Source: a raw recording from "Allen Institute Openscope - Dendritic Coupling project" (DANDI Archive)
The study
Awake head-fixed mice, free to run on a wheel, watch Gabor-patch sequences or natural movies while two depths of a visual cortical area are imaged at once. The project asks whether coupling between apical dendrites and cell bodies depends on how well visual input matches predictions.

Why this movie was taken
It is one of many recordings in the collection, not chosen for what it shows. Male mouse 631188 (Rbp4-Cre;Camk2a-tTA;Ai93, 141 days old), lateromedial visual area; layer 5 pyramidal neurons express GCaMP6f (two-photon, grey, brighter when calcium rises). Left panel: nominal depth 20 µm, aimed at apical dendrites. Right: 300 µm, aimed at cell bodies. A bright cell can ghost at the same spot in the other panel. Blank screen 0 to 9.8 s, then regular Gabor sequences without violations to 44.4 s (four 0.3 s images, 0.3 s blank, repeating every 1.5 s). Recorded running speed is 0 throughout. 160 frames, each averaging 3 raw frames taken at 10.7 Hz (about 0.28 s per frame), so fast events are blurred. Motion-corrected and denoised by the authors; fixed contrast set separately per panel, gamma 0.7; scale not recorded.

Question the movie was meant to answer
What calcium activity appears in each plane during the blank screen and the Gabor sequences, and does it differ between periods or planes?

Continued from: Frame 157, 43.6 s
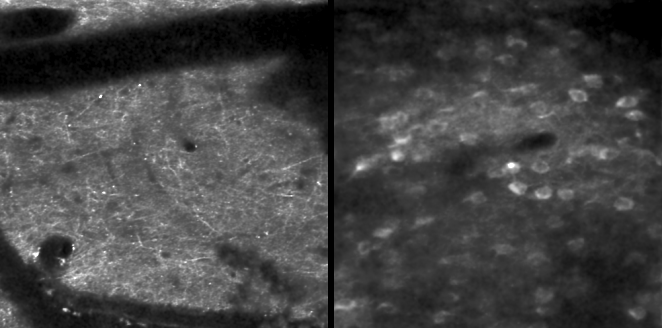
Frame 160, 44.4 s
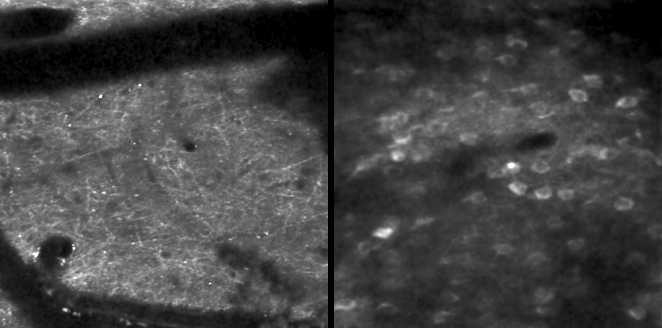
Layer 5 ends the recording as it began, with brief bursts passing between a few cells. A tapered soma or process near the edge of the deep plane is bright at 43.6 s, weaker by 43.8 s and near baseline by 44.1 s, while a soma across the plane fades with it. A lower neuron, one of the two that peaked at 42.7 s, is dim at 43.8 s, flares by 44.1 s and is brighter at 44.4 s, probably a fresh burst. It begins around the end of the twenty-third sequence, so a late response or spontaneous firing is possible.

In layer 1, the diagonal line and a few straight processes that still stood slightly above the mesh at 43.6 s sink back by 44.1 s. The new flare has no clear superficial partner.

Overall, single cells and branches fire sparsely, but the population responds to the Gabors: tuft mesh and deep neuropil rose strongly with the first sequence, and the mesh lifted at about 0.3 to 0.7 s into most later ones. Visual drive is therefore well supported for the pooled signal and for the elongated and far-edge cells, but not for most somata. Three sets of branches repeatedly fired with particular somata, which suggests coupling without tracing it.

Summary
Layer 5 pyramidal neurons receive input on basal dendrites near the soma and on an apical tuft in layer 1. Back-propagating spikes and dendritic calcium spikes can link these compartments. In this still mouse, GCaMP6f showed sparse bursts of single cells and branches on top of field-wide rises shared by both planes.

During the blank screen, single somata took turns, several layer 1 processes lit up together at 0.6 to 0.8 s, and one weak field-wide rise peaked at 5.6 s. When the Gabors began, tuft mesh and deep neuropil brightened everywhere, peaking at 10.3 s and falling by 11.4 s. Smaller rises followed in many later sequences. Most somatic bursts faded within one or two seconds, as expected of calcium clearance and indicator release.

Multi-branch events in layer 1 at 24.0, 28.8, 36.6 and 40.2 to 41.3 s are probably tuft branches, although axons remain possible. The 24.0 s set returned at 40.2 s and the 28.8 s set at 41.0 s. By 44.4 s, layer 1 was near mesh level while one soma remained bright.

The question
The movie answers this largely. Both planes carry spontaneous activity during the blank: somatic bursts (0.0, 4.2, 5.3 s), processes (0.8 s) and a weak shared rise (5.6 s). The periods differ. The Gabor onset raised both planes about three times as much as that spontaneous rise, and the mesh was higher 0.3 to 0.75 s into a sequence than at its start in 16 of the 21 later sequences that could be compared, against 7 or 8 when the windows were moved half a cycle. The locking was weaker in the deep neuropil. Vessel interiors stayed dark and the tissue did not shift sideways, so stray light or lateral motion is unlikely; arousal and small changes in depth are not excluded. A V1 session of the same mouse shows a similar onset rise, while another still mouse shows little onset response in LM but a sequence-locked one.

The planes differ in texture rather than timing: deep bursts are frequent and cell-by-cell, while strong superficial events are rarer and often span several segments. Large multi-branch events are commoner during Gabors, but that period is 3.5 times longer and one occurs in the blank. The spot at 15.9 s may be a ghost. Coupling is suggested by repeated pairs but untraced, and without violations prediction effects cannot be tested.

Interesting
1. Three sets of layer 1 processes fire with particular somata: a straight process with the round soma (12.6, 14.8, 19.5, 41.9 s), one segment group with a soma beyond the vessel (28.8, 41.0 s, weakly 31.3 s), and a branching group with another (weakly 34.1 s, strongly 36.6 s). The first two somata also burst without their branches (26.2, 38.3 s; 15.9, 27.4 s). This matches the one-way coupling reported in V1, where tuft events nearly always accompany somatic ones but about 40% of somatic events fade before the tuft [PMC6974354]. Confidence is moderate for the pairing, low for a shared parent. Sparse labelling with volumetric imaging could trace the branches.

2. An elongated cell and a far-edge cell are silent throughout the blank, then flare together about 0.4 to 0.7 s into several sequences (10.3, 13.4, 17.9, 22.3, 31.3 and 40.2 s). They probably share tuning to an early image. Confidence is moderate: the elongated cell responds in about half the sequences and also fires at other phases (28.8, 39.4 s). Many repeats with shuffled image order would test this.

3. The population response is largest to the very first sequence, though later sequences vary and some evoke none. Adaptation to a repeated pattern or an arousal response to the screen change could both do this. Confidence is moderate for the drop, low for the cause. Repeated blank-to-Gabor onsets with pupil tracking would separate them.

